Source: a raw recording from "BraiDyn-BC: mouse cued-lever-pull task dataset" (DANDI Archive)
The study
A shared dataset of 25 water-restricted, head-fixed mice imaged over 15 sessions while learning to pull a lever with the right forelimb within 1 s of a tone and hold it for water. It was collected to relate cortex-wide activity to movement and learning.

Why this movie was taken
One recording of many, not chosen for its content. Awake female VGluT1-Cre::Ai162 mouse VG1-GC#130, training day 12 (52 of 189 trials rewarded). Wide-field imaging through intact skull; GCaMP6s in excitatory neurons reports population calcium, not single cells. Olfactory bulbs top, visual cortex bottom, left hemisphere left. Left panel: blue-excited fluorescence, fixed contrast. Right panel: blue minus violet dF/F (brighter = more active), relative to each pixel's 25th percentile in this clip, -6.8% to +37.1%; some blood-flow signal remains on vessels. Clip 0-59.4 s, 199 frames, about 0.3 s each (9 raw frames averaged, blurring faster events). No scale. Tones at 3.8 and 33.8 s (successful pulls), 56.1 s (missed); water at 3.9 and 34.5 s. Lever-pull bouts, often with licking, also occur between tones, e.g. 8.6-9.4, 16.5-18.9, 22.0-24.7, 43.3-44.8, 47.0-48.8 s.

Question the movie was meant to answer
How does activity across dorsal cortex vary over time and place, and does it relate to tones, pulls, licking, water or body movement?

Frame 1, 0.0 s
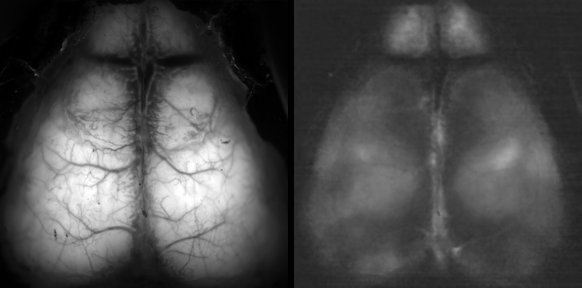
The dorsal cortex of this mouse is a set of linked sensory, motor and association areas in two hemispheres joined by the corpus callosum. Its glutamatergic neurons carry GCaMP6s, which brightens as calcium enters during spiking and synaptic input. Each pixel therefore pools many cell bodies and the neuropil around them, and the indicator's slow decay outlasts the spikes. In other studies of cued licking and reaching, a tone recruits auditory and frontal motor areas, and movement then spreads activity across sensorimotor and midline cortex. The experiment asks how such patterns track cue, right-forelimb pull, licking and water in a mouse that is still often unsuccessful on day 12.

Nearly four seconds before the first tone, the cortex is neither silent nor globally active. An oblique band in the right lateral sensorimotor cortex, probably forelimb or neighbouring face somatosensory cortex, is the most active cortical site, about 19% above reference; its left counterpart is somewhat weaker. Broader bilateral patches lie behind it, while medial frontal cortex stays low. A lever pull (0.0-0.4 s) and lick contacts (0.0-0.2 s) are recorded here, so paw and mouth feedback is a likely source, although the clip starts too late to show how it arose. The olfactory bulbs are also elevated, perhaps through sniffing. The bright midline follows the sagittal sinus, so it probably reflects blood flow.

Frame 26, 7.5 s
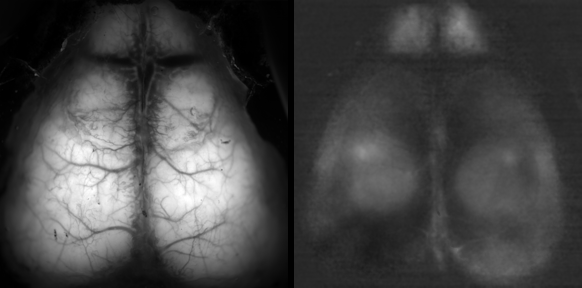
The cortex passes from a lull into a brief bilateral frontal-motor burst as the first rewarded pull begins, then into a long somatosensory state. By 2.4 s excitatory activity has fallen almost everywhere. Both frontal motor areas and the anterolateral margins rise at 3.6 s and peak at 3.9 s, with frontal cortex about 22% above reference and central somatosensory cortex much less active. Tone, pull and lick contacts all begin at 3.8 s, too close together for an ordinary cued reaction, so the mouse was probably already preparing or starting to move. The burst has mostly waned by 5.1 s, and visual cortex is briefly elevated at 4.2-4.8 s, strongest posterolaterally.

A compact focus, probably forelimb somatosensory cortex, is distinct by 4.5 s, stronger on the left, opposite the pulling limb. It persists through 7.5 s above broader bilateral patches, perhaps hindlimb and trunk cortex. Pulling is recorded throughout (3.8-7.5 s), with licking at 3.8-5.5 and 6.7-7.5 s, so continuing paw, postural and mouth feedback probably sustains these areas rather than slow indicator decay. The bulbs reach a low at 3.6 s and recover by 5.1 s, possibly reflecting changed sniffing, though blood flow could contribute.

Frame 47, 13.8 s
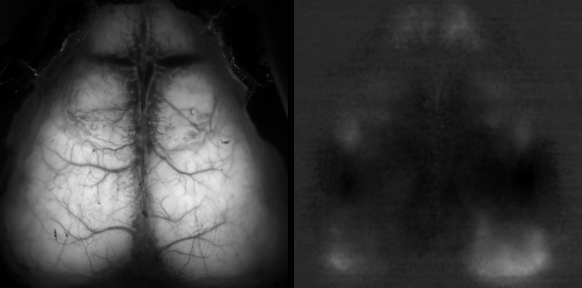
The cortex moves from a sustained somatosensory state into a brief, widespread lull, then a visual-dominated pattern. The forelimb and hindlimb-trunk areas stay active through 8.1 s, after the first bout has ended, and soften by 8.4 s, just before the 8.6-9.4 s bout. The forelimb focus stands out again in both hemispheres at 9.6 s, stronger on the left, and is strong on the right by 9.9 s. This fits paw, licking and postural feedback, but activity is higher in the gap between the bouts than during the second, so it does not simply follow lever displacement.

By 10.8 s the forelimb focus has merged into broader activity reaching farther back and sideways. By 11.7 s somatosensory cortex and the bulbs have dropped sharply, leaving medial frontal and posterior midline cortex, probably retrosplenial, relatively active. Frontal and sensorimotor areas partly rebound from 12.3 s, as a short pull (12.2-12.6 s) with licking is recorded, peaking near 8% in left forelimb cortex at 12.9 s. They rise gradually, without an abrupt frontal burst.

By 13.8 s most of the cortex has fallen again and the right visual cortex is strongly active, the left only in a small patch, alongside small anterolateral foci. No tone or pull is recorded in this frame, so spontaneous activity is plausible, although visual input, eye movement or a state change before movement is possible.

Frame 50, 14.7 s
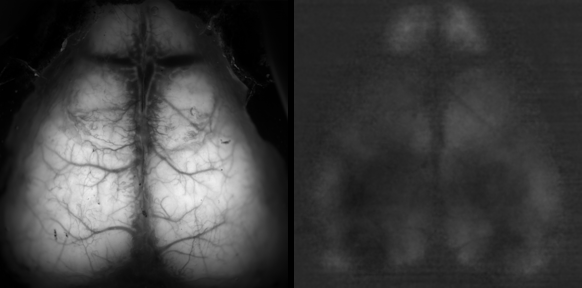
The cortex fires a brief, almost synchronous burst in both hemispheres, around a very short lever pull at 14.3 s. In the 0.3 s average from 14.1 s the visual-dominated state gives way to strong GCaMP6s signal in frontal motor cortex, about 23% on the right and 19% on the left, and along the lateral margins, while central somatosensory cortex responds less. The pattern fades together through 14.4 s, leaving faint medial frontal, posterior medial and lateral activity at 14.7 s. Such a fast fall, given the slow indicator, suggests that spiking stopped soon after onset.

No lick contact accompanies this pull, and the load sensor reports little body movement over 14-16 s, so sustained licking or whole-body effort is not needed to recruit these areas. A motor command for the brief pull, or an arousal shift alongside it, is probable; the averaged frame cannot show which came first. The abnormal widespread discharge reported in some GCaMP6 lines (PMC5604087) remains possible, but the coincidence with a pull favours a behavioural origin.

The olfactory bulbs behave differently, dimming from 13.5 to 14.1 s and rising bilaterally by 14.7 s, perhaps with a change in sniffing.

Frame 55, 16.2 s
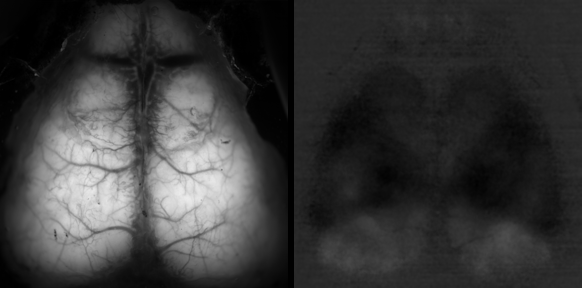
Sensorimotor cortex falls into a deep bilateral quiet phase after the burst while visual cortex stays relatively active. By 15.0 s GCaMP6s signal is below its low reference level in frontal and sensorimotor areas. It is lowest laterally at 15.3 s, at or near the display floor, so the true depth is hidden. Excitatory neurons there have probably lost recurrent and thalamic drive, perhaps with recruited inhibition or a pause in movement. Blood volume rising about a second after the burst could exaggerate the dip if the violet correction is incomplete.

Recovery is slower and uneven: left central sensorimotor cortex lightens by 15.9 s while right lateral cortex stays low, and both have partly recovered at 16.2 s as visual activity broadens. The left lead, opposite the pulling limb, could be preparation for the 16.5 s bout, but the signal remains low, so that is tentative. The bulbs stay raised after cortex drops, then fade to near reference, so their drive, perhaps sniffing, is partly separate.

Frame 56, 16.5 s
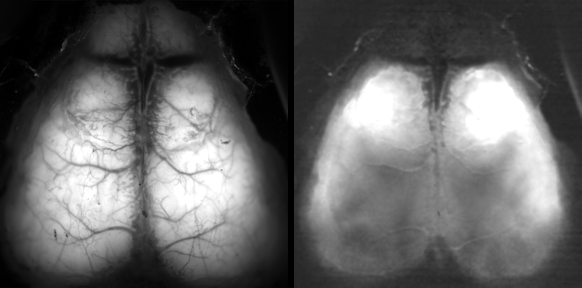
Frontal motor cortex in both hemispheres goes from quiet to intense excitation within one 0.3 s frame, as the 16.5-18.9 s pull bout begins. GCaMP6s signal reaches the display ceiling in anterolateral frontal cortex, so its true peak is hidden, and it extends down the lateral margins, somewhat more strongly on the right. Central somatosensory and visual cortex rise much less, and the bulbs stay low.

Recurrent and motor-thalamic excitation probably drives the surge. Lick contacts are recorded from 16.7 s, so the lateral signal may reflect preparation or movement of the mouth and face. The bilateral spread suggests licking or whole-body effort as well as the right-forelimb pull, and weakens my earlier idea that the left central lead was preparation. The layout repeats the burst around the 14.3 s pull, which strengthens its link to pull onset, although arousal at movement onset would look the same. Frame averaging cannot show whether activity preceded the pull. The brain image shifts by less than a fifth of a pixel, too little to create such broad motor patches.

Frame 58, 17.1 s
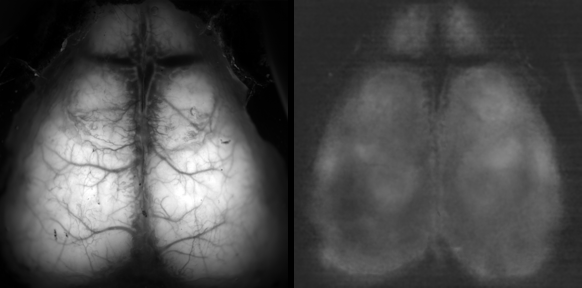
The frontal motor burst collapses within about 0.6 s, although the listed pull bout continues until 18.9 s. This ties the burst to movement onset or a brief synchronous discharge rather than to sustained pulling. At 16.8 s GCaMP6s signal has already dropped sharply, lingering in right frontal cortex and along the lateral margins. By 17.1 s most of cortex is dim. Firing probably stopped early, perhaps through recruited inhibition, as calcium cleared.

Somatosensory cortex now stands out weakly: a patch on the right, probably forelimb, and smaller left central and lateral foci. Paw or face feedback could drive these, but the stronger right side, ipsilateral to the pulling limb, argues against a simple right-forelimb response.

The olfactory bulbs brighten as cortex falls, repeating the sequence after the 14.1 s burst. Post-burst sniffing is plausible, though breathing is not shown. The midline and vessel brightening at 16.8 s probably reflects motion or blood flow, not neuronal activity.

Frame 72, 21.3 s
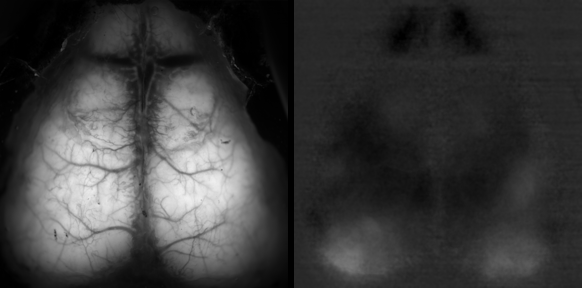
The cortex shifts from frontal drive into sustained limb somatosensory activity, then into a visual-dominated quiet state. At 17.7 s GCaMP6s signal separates into an oblique band, probably forelimb cortex, and a more medial posterior patch, probably hindlimb and trunk, in both hemispheres. These persist at 18.6 s while lateral frontal cortex falls below reference, then soften and fade by 19.8 s, after the bout ends at 18.9 s. Paw and postural feedback through the thalamus probably sustains them. The stronger right side suggests the left paw or body bracing contributes, not only the pulling limb.

Visual cortex rises as somatosensory activity wanes, and by 20.7 s it dominates, now more strongly on the left, the reverse of 13.8 s. A release from movement-related drive is plausible, though eye movement or visual input is not excluded.

The olfactory bulbs stay high through 19.8 s, then drop, falling below reference by 21.3 s. They outlast the bout, perhaps because sniffing continued before slowing, although blood-flow changes could contribute.

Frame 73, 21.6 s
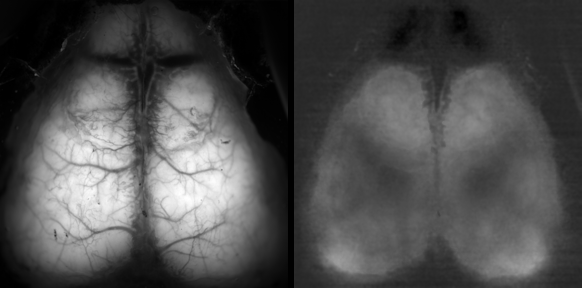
Frontal motor cortex in both hemispheres switches from quiet to moderately active within one frame, about 0.1-0.4 s before the 22.0 s pull bout. GCaMP6s signal rises across nearly all of dorsal cortex, most in a broad frontal territory reaching close to the midline, while central somatosensory cortex stays relatively low. Preparatory firing in recurrent motor cortex-thalamus loops is plausible, since no pull or lick contact is recorded in this frame. So is arousal, or a small movement too weak to be registered.

This is another abrupt frontal rise close to a pull, after those beginning at 3.6, 14.1 and 16.5 s, but it is weaker than the last two, more symmetric and less concentrated along the lateral margins. Either fewer neurons are recruited or the rise is still under way. Low somatosensory signal suggests that limb feedback has not yet arrived.

Visual cortex also strengthens, from about 6 to 15% on the right and 9 to 14% on the left, most along its posterolateral edges, so the change is not purely motor. The olfactory bulbs remain below reference, again separate from the frontal surge.

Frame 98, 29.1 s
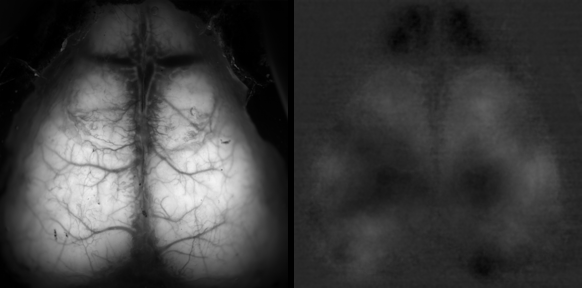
Sensorimotor cortex repeats the earlier bout sequence, with a frontal rise giving way to limb somatosensory activity, which strengthens the link to movement and its feedback. The frontal rise peaks near 17% at 21.9 s, around the start of the 22.0-24.7 s bout, together with right posterolateral visual cortex. By 22.8 s GCaMP6s signal fills the probable forelimb band and hindlimb-trunk patch in both hemispheres, with a right forelimb focus. These persist at 24.0 s as frontal and lateral cortex quieten, then weaken by 25.2 s. Paw and postural input probably sustains them; the bilateral pattern again suggests bracing as well as the pulling limb.

At 26.7 s nearly all of cortex is elevated, around a short pull at 26.5-26.8 s without licking. Visual and limb cortex exceed frontal cortex, so a pull does not always bring a strong frontal burst. Lateral somatosensory cortex dips by 27.9 s, but less deeply than at 15.3 s and with visual cortex still raised. By 29.1 s this reverses: frontal and lateral cortex recover weakly while central somatosensory cortex falls low.

The bulbs climb during the bout, are brightest at 25.2 s and fall below reference by 29.1 s, again outlasting pulling, perhaps through sniffing.

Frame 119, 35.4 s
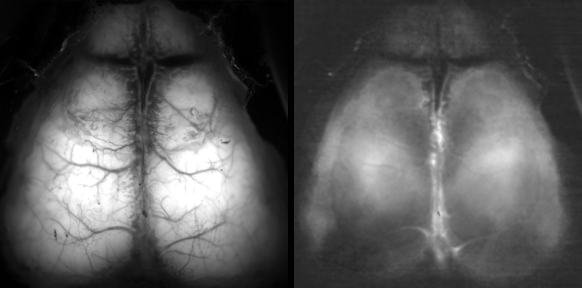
Frontal motor cortex now engages between cue and pull, and limb somatosensory cortex follows. Before the tone, both visual cortices flash to about 22% at 29.4 s as a pull bout begins (29.3-30.0 s, licking from 29.6 s), then frontal activity and a right forelimb focus rise by 30.0 s. By 31.2 s frontal signal wanes while somatosensory activity persists, probably as movement feedback, and the bulbs brighten, again later than cortex.

Cortex then falls quiet, with central somatosensory cortex lowest at 33.3-33.6 s. The tone starts at 33.8 s. In the 0.3 s average from 33.9 s, both frontal motor areas jump by about 18%, joined by the lateral margins, while central somatosensory cortex stays suppressed. The first pull and lick contact, and the water, are not recorded until 34.5 s. This rise therefore precedes the registered movement and the reward, and is probably a cue response or preparation of pull and lick; body movement below the sensors' reach is not excluded.

Frontal signal dips at 34.5 s and rises again as forelimb and hindlimb-trunk cortex become strongly active bilaterally by 35.4 s, probably from paw, postural and licking feedback. Near equality of the two sides argues against a purely contralateral response. The bright sinus and veins probably reflect blood flow.

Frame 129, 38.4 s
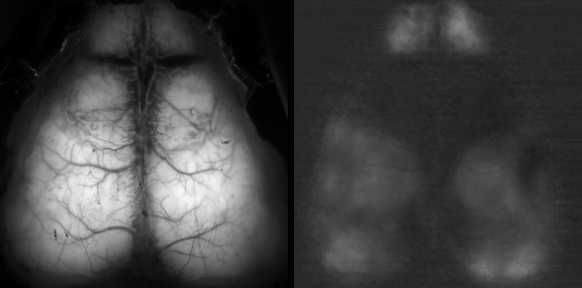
Cortex leaves the rewarded movement state in stages, with frontal drive fading first, then limb somatosensory activity, as visual cortex takes over. Forelimb cortex peaks at 35.7 s, near 26% on the left and 31% on the right, its strongest response so far. From 36.0 to 36.9 s frontal GCaMP6s signal wanes while the forelimb and hindlimb-trunk areas decline more slowly in both hemispheres, almost equally. Licking is recorded until 36.8 s, with another short pull at 36.5-36.8 s, so mouth, paw and postural feedback probably sustains them rather than indicator decay alone. That second pull brings no new frontal rise. The same order followed the 16.5 s bout, when no water is listed, so reward is not needed for it.

Visual cortex begins to rise at 37.2 s, mainly on the right, before somatosensory activity has gone. By 38.4 s the forelimb band has collapsed, leaving faint central patches, while right lateral somatosensory cortex dips below its surroundings, perhaps through recruited inhibition or lost face input.

The olfactory bulbs rise by 36.0 s and stay high as cortex quietens, the lag seen before, possibly from sniffing. The midline venous signal fades between 35.7 and 36.9 s, faster than the somatosensory signal, supporting a blood-flow origin.

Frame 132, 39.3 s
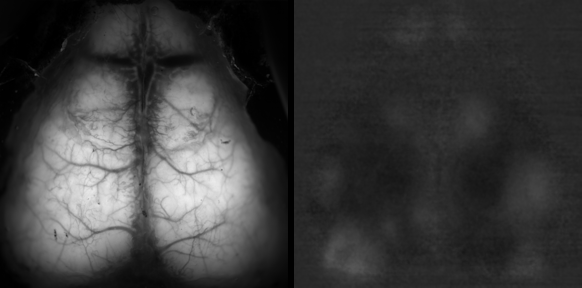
Somatosensory cortex completes its withdrawal from the rewarded movement state, and the cortex settles into a low, patchy pattern. The central hindlimb-trunk patches nearly vanish by 38.7 s and lie below reference in both hemispheres by 39.3 s. Such a quick fall suggests that thalamic and recurrent drive to these neurons has dropped, probably as limb and postural feedback ends, with recruited inhibition possible.

Right lateral somatosensory cortex, perhaps whisker or face cortex, does the opposite: its dip is replaced by a focus at 38.7 s that weakens, then broadens by 39.3 s, so that suppression was brief. The left lateral foci, at least as strong at 38.7 s, mostly fade by 39.0 s. Small medial frontal patches, stronger on the right, also emerge at 39.3 s. No pull or lick is recorded in this interval, so whisking, spontaneous activity or early preparation is plausible.

Visual activity fades first on the right and persists on the left, so each hemisphere's visual state runs partly independently. The olfactory bulbs decline steadily, again after movement-related cortex, perhaps as sniffing slows.

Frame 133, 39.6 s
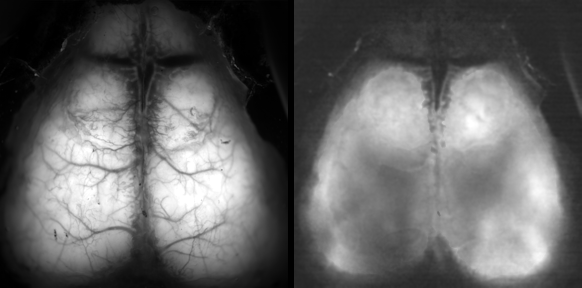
Excitatory neurons across nearly the whole dorsal cortex fire together within one frame, ending the quiet state as a pull begins at 39.7 s and licking at 39.8 s. GCaMP6s signal surges by about 25% in both frontal motor areas and strongly along the lateral margins, while central somatosensory cortex rises least, the layout seen around the pulls at 14.3 and 16.5 s. The peaks in right medial frontal and right lateral cortex sit where weak foci were already present at 39.3 s, so these sites may have been primed or recruited first, though frame averaging hides the true order.

Unlike the earlier bursts, this one engages right visual cortex as strongly as frontal cortex, near 29%, while the left reaches about 17% and responds mainly at its posterolateral edge, reversing the left visual bias just before. No tone falls here, so a self-initiated pull, with arousal acting through thalamic and neuromodulatory input, is probable. The abnormal discharges described in some GCaMP6 lines are usually frontal and lateral and only occasionally reach visual cortex, at lower amplitude (PMC5604087), which this event fits poorly. The olfactory bulbs do not join in.

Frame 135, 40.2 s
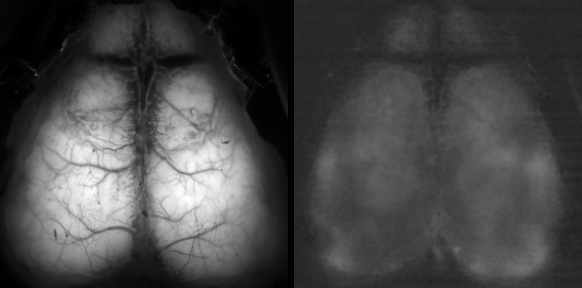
The cortex-wide burst ends almost as abruptly as it began, although pulling and licking continue until 40.5 s, so it belongs to movement onset rather than to sustained pulling. GCaMP6s signal has fallen steeply by 39.9 s, while keeping the frontal and lateral layout, and by 40.2 s frontal motor cortex is at about a third of its peak. Excitatory neurons probably fired only briefly before recruited inhibition or loss of recurrent drive silenced them. The rapid collapse repeats those around the pulls at 14.3 and 16.5 s, which fits a stereotyped onset transient.

Central somatosensory cortex, the least active region during the burst, now stands slightly above its surroundings. Weak bilateral central patches and a probable right forelimb focus emerge, resembling 17.1 s. Paw, mouth or postural feedback from the continuing pull and licking probably drives them. Lateral foci and the posterolateral visual margins fade more slowly, and the strong right visual bias is mostly gone.

The olfactory bulbs brighten slightly from 39.9 s as cortex falls, as after the earlier bursts, which fits a post-burst change in sniffing; a blood-flow contribution remains possible.

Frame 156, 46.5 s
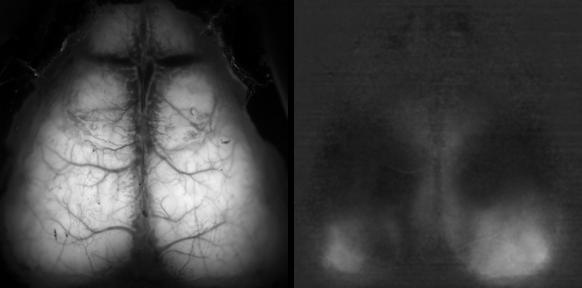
The cortex cycles from post-burst somatosensory activity through a deep, almost global trough, into another pull bout and back to a visual-dominated state. Forelimb and hindlimb-trunk cortex peak at 40.8 s, just after the pull ends, and only faint patches remain at 41.4 s. By 42.0 s nearly the whole dorsal cortex is suppressed, visual areas included, its lowest level so far. At 42.3 s medial frontal, probable retrosplenial and left visual cortex recover first. Around the onset of the 43.3-44.8 s bout both visual areas are below reference again. Low sensorimotor activity therefore does not by itself release visual cortex, which weakens my earlier suggestion.

This bout, with licking at 43.3-43.9 s, brings only a gradual frontal rise to about 8%, so the abrupt burst is not obligatory. At 44.4 s the forelimb bands and hindlimb-trunk patches are active bilaterally, again consistent with paw and postural feedback, and they fade by 45.6 s. By 46.5 s right visual cortex is strongly active and the left only focally, recalling 13.8 s; an internally generated pattern is plausible, but eye movement or visual input remains possible.

The olfactory bulbs are high at 41.1-41.4 and 44.4-45.6 s and low in between and afterwards, so they broadly follow the somatosensory state with a short lag, perhaps through movement-linked sniffing.

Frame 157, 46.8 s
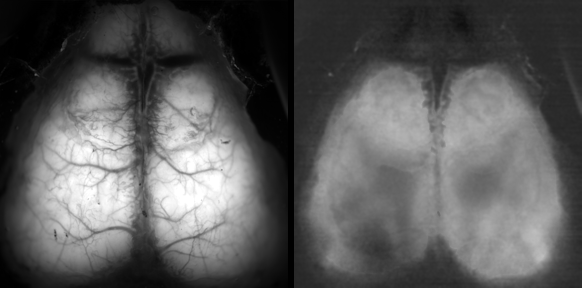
Excitatory neurons across most of dorsal cortex rise together within one frame, just before or at the start of the 47.0-48.8 s pull bout, when licking also begins. GCaMP6s signal rises strongly and almost symmetrically in both frontal motor areas, by about 19%, down the lateral margins and along the probable retrosplenial midline, while central somatosensory cortex lags as two low patches. This resembles 21.6 s, also just before a listed bout, so preparatory motor cortex-thalamus firing or an arousal shift is plausible, with limb feedback yet to arrive. The 0.3 s average may already include pull and lick onset.

The visual hemispheres keep their earlier asymmetry: right visual cortex stays near 21% with a posterolateral peak, about twice the left, whose medial part remains among the least active areas. The visual rise at 46.5 s came one frame before the frontal one, so the broad drive adds to the local visual state rather than starting it.

The olfactory bulbs stay at or below reference, again not joining the surge.

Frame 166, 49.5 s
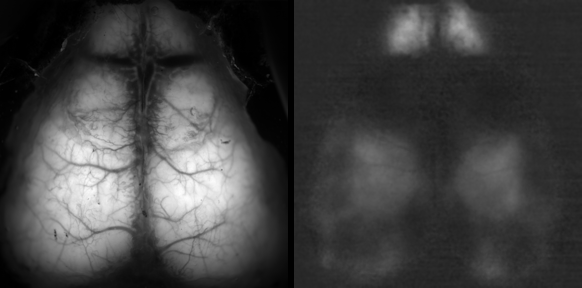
The cortex moves from motor-onset drive into limb-feedback activity during the 47.0-48.8 s pull bout. The broad surge has mostly collapsed by 47.4 s, early in the bout, so it fits movement onset better than sustained pulling. By 47.7 s GCaMP6s signal separates into the probable forelimb and hindlimb-trunk areas of both hemispheres, while lateral somatosensory cortex, perhaps whisker cortex, stays low. A smaller diffuse rise at 48.0 s, including anterolateral cortex, may mark another pull or lick. The forelimb bands then sharpen through 49.2 s as frontal cortex falls silent, and soften by 49.5 s. Paw and postural input through the thalamus probably sustains them, again bilaterally.

The right visual bias is gone by 47.4 s, so my suggestion that the surge left the local visual state intact holds only briefly; small visual patches return by 49.5 s.

The olfactory bulbs climb from 47.4 s and remain strongly active after the bout, probably through sniffing, with blood flow a possible contributor.

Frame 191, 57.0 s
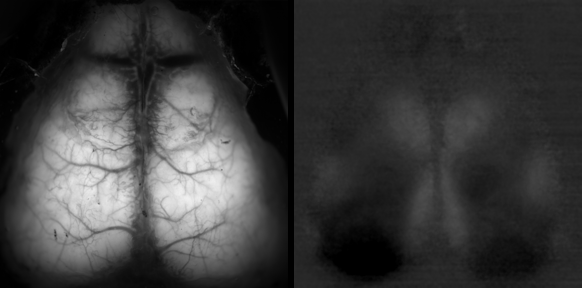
Dorsal cortex alternates twice between frontal-lateral and limb somatosensory states, then enters a midline state with suppressed visual cortex after the missed tone. Frontal motor and lateral areas are active at 50.7 and 54.6 s while central somatosensory cortex is low; the limb areas dominate at 53.4 and 55.8 s. The first limb state follows a pull bout at 51.7-52.9 s with licking. The second follows lick contacts at 54.9-55.2 s without a pull, and its frontal-lateral rise begins by 54.3 s, before the first contact. Licking, or movement around it, can therefore accompany both states without the lever. The olfactory bulbs are high in both limb states and below reference at 54.6 s, so they again follow the somatosensory phase, perhaps through sniffing.

The limb state is already fading when the tone comes at 56.1 s. Frontal cortex stays near reference at 56.1-56.7 s, whereas it jumped within 0.4 s of the rewarded tone at 33.8 s. By 57.0 s only modest medial frontal, probable retrosplenial and lateral activity remains. Recent licking or inattention may have contributed to the miss, but one trial cannot show this.

Visual cortex falls far below reference by 56.7 s, deepest on the left. Its decline begins at 55.8 s, before the tone, so a spontaneous down-phase is likelier than sound-driven inhibition.

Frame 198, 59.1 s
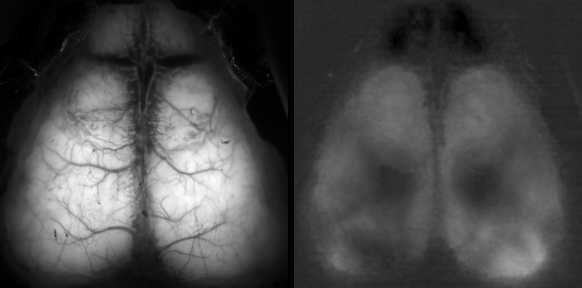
The cortex sinks from a midline state into a sensorimotor and visual trough, then abruptly re-enters a broad frontal-lateral state. Medial frontal and probable retrosplenial cortex strengthen together at 57.3 s and weaken by 57.6 s, with medial frontal cortex partly recovering at 57.9 s, consistent with their known reciprocal connections. Central somatosensory cortex then falls further, deepest around 58.5 s, probably as limb input and recurrent drive are lost.

Left visual cortex partly recovers at 57.3 s, then dips again to about -7% at 57.9-58.2 s, some 2 s after tone onset. A second dip without a second sound fits spontaneous fluctuation better than sound-driven inhibition; in other mice, sound-evoked visual activity has been explained by small body movements (PMC9905016).

Right visual cortex rises first, at 58.8 s. By 59.1 s GCaMP6s signal increases in both frontal areas and along the lateral margins, with right visual cortex strongest and central somatosensory cortex still lowest. This resembles 21.6 and 46.8 s, so arousal or movement preparation is plausible, and no pull or lick is recorded in this interval. The olfactory bulbs drop sharply by 57.6 s and stay low, tracking the somatosensory trough, perhaps through reduced sniffing.

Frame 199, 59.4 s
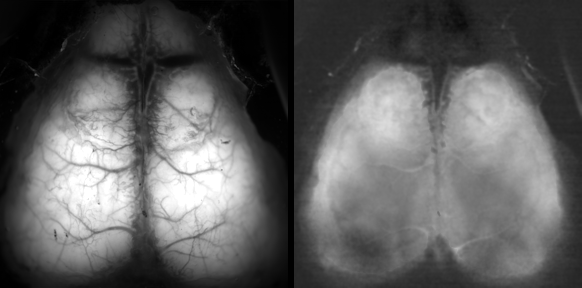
Excitatory neurons in both hemispheres escalate the 59.1 s rise into a strong frontal-lateral surge as a pull and a lick contact are recorded at 59.4 s, so that moderate state was probably its leading edge, beginning just before the movement. GCaMP6s signal climbs steeply, to about 26% in frontal motor cortex, slightly more on the left, and down both lateral margins. Recurrent cortical and motor-thalamic excitation probably amplifies it. Central somatosensory cortex also rises, but remains relatively low, as expected if limb feedback is only beginning.

Right visual cortex does not share the increase: its strong focus softens and loses its lead to frontal cortex, while medial left visual cortex stays among the least active areas. The earlier visual activity therefore did not simply grow into the surge.

No tone falls here, so a self-initiated pull with licking or accompanying arousal is the likeliest cause. The olfactory bulbs recover partly but do not join in. The clip ends before any collapse or somatosensory phase can be tested.

